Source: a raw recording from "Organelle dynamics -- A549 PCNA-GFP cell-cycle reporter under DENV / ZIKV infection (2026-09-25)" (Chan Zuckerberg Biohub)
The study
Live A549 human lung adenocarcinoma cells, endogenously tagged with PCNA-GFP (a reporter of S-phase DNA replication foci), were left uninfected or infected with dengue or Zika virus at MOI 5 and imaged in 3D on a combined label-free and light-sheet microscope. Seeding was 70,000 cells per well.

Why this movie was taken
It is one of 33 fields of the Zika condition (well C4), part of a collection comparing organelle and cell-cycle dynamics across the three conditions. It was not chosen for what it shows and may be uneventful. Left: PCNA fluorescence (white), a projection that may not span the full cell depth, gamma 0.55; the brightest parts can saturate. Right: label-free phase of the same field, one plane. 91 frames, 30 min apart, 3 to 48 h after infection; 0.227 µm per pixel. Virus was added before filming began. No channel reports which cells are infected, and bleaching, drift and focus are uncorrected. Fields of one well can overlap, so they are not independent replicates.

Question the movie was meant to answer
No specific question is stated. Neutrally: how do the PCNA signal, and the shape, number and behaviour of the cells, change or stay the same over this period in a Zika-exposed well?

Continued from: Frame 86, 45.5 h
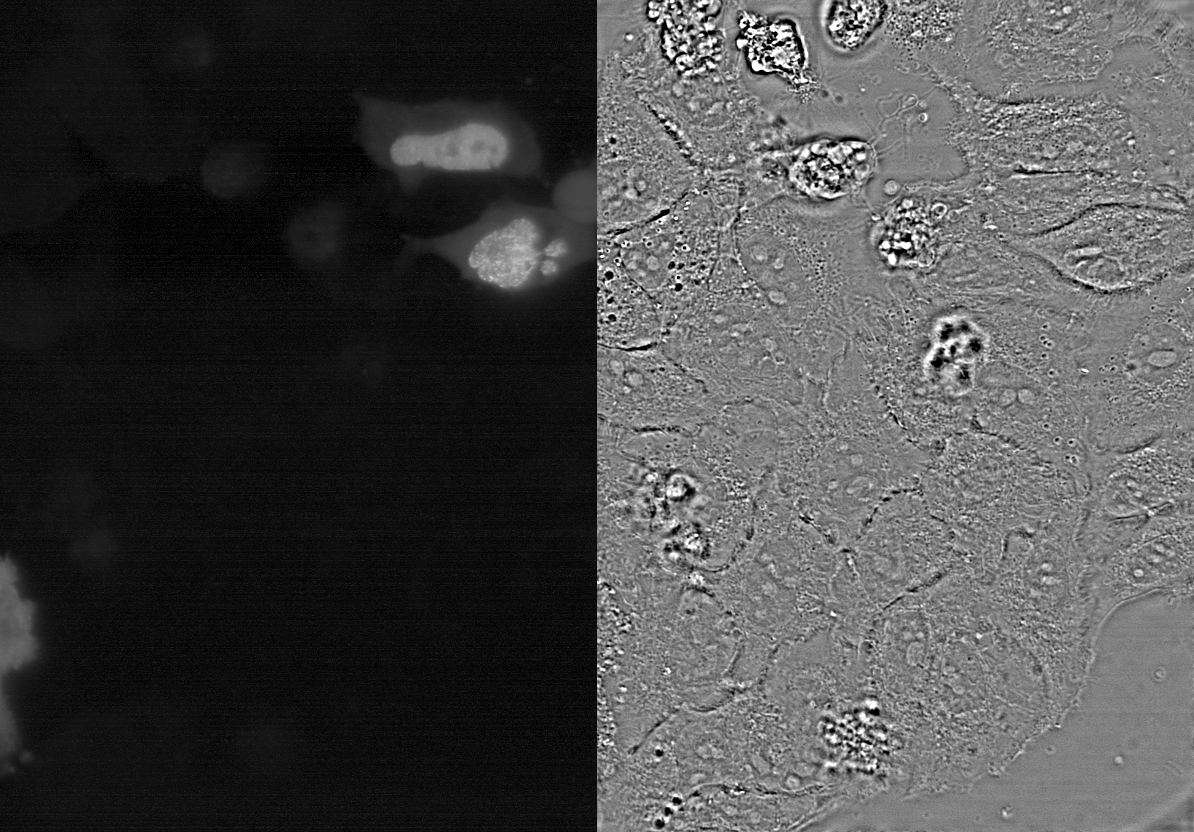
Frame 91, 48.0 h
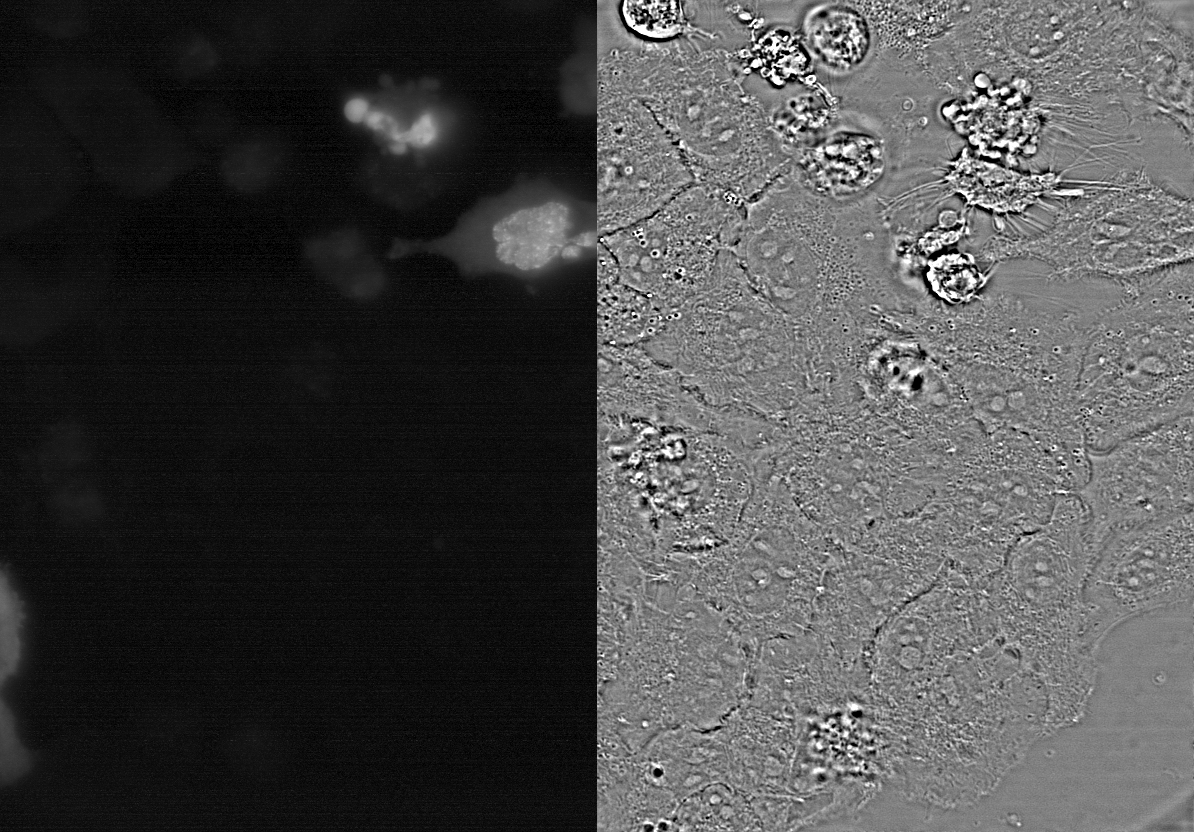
Death now reaches the middle daughter, ending the long G2 noted earlier. Its nucleus stays smooth and flat through 47.5 h, about 5 h after its foci were lost, yet by 48.0 h PCNA sits in bright globules and the body blebs on retraction fibres. This fits rapid apoptosis with nuclear fragmentation. Unresolved damage from its 18-hour S phase may have held it in G2 and then killed it, but Zika or phototoxicity remain possible.

Unlabelled neighbours fail too: one contracts at 47.0 h and is a compact, blebbed body by 47.5 h, and another is drawn in on retraction fibres by 48.0 h, perhaps dying. Substrate is further exposed there, while the lower sheet stays largely intact.

The lowest daughter's foci soften to rim and patch labelling about 19 h after S-phase entry, so completion is unproven. The left-edge cell stays as two smooth, spread bodies, supporting division over death. The upper-right daughter is still round at 46.0 h, at least 2 h after rounding; afterwards only pale, smooth, PCNA-filled bodies show at the field edge, so whether it divided is not settled. Infection status remains unknown.

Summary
These A549 cells spread as an epithelial island, and PCNA-GFP reports when the few visibly labelled cells replicate DNA: the clamp gathers into foci in S phase, disperses afterwards, and mixes with cytoplasm at mitosis. Early cycling was orderly. The lower-left cell divided by 7.5 h and the lower cell of the upper pair by 13.0 h. The upper cell entered S phase near 5.0 h, finished by 14.5 h and divided by 16.0 h.

Their descendants fared less uniformly. Three of the upper pair's four daughters entered S phase between 24.5 and 27.5 h, and the misshapen lowest one by 29.0 h. One died during replication, fragmenting by 29.5 h. The middle one took about 18 h to replicate, then fragmented at 48.0 h. The lowest still showed S-like labelling after about 19 h. The fourth lost distinct foci near 39 h, rounded by 44.0 h and was still round at 46.0 h.

Unlabelled cells also divided, one caught in anaphase at 15.5 h; the vesicle-rich cell probably divided near 9 h and again near 37 h. Persistent blebbed bodies accumulated from 21 h, and exposed substrate opened in the upper island from 37 h, while the lower sheet stayed largely intact.

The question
Partly answered. The movie shows both cycling and loss in a Zika-exposed well. PCNA goes from foci (3.0, 9.5 h) to smooth nuclei (15.0 h) and new foci (29.5 h), then to fragments in a dying cell (48.0 h). The sheet first becomes more crowded, with divisions around 7.5, 13.0 and 16.0 h, then accumulates death-like bodies by 29.5 h and a gap by 48.0 h. Roughly ten such bodies are in view at 48.0 h, against about one or two in each of three uninfected fields, which end nearly confluent; this fits virus-induced killing, but these are few fields from one well per condition and infection is unmarked. Cells cross the field edges, and few carry clear PCNA signal. Slow S phase is weaker evidence: four S phases in one uninfected field took about 11 to 15 h. Crowding, phototoxicity or replication damage could contribute.

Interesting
1. Replication was very long in some descendants: one S phase took about 18 h, then G2 lasted about 5 h before death; the lowest daughter was unfinished after 19 h. A first-generation cell took 9 to 10 h, but another exceeded 11.5 h, a third descendant took only about 11 h, and uninfected cells took 11 to 15 h, so the fast cell may be the outlier and the excess is modest. This could mean replication stress; two slow cells cannot show a viral effect. Compare many PCNA tracks across uninfected and reduced-light wells, then stain γH2AX and viral antigen.

2. The lowest daughter's nuclear fragments carried PCNA foci alongside its main nucleus (29.5 h), suggesting micronuclei or lobes that replicate. I am moderately confident; hidden bridges might join them. A labelled cell in an uninfected field also emerged from mitosis with lobed, fragmented nuclei that formed foci, so this need not be viral. Use 3D DNA and lamin imaging with EdU.

3. One cell's dark bodies, present at 3.0 h, multiplied and grew from about 1.1 to 1.6 µm by 31.5 h, were shared between daughters, and largely disappeared from view after the second division. Similar cells occur and become commoner in uninfected fields, which argues against a Zika-specific effect. Dense nucleoli look bright in the same phase images, so lower-index vacuoles seem possible, but defocus could invert contrast and leave lipid droplets plausible. Test with BODIPY, endolysosomal and ER markers, plus viral antigen.

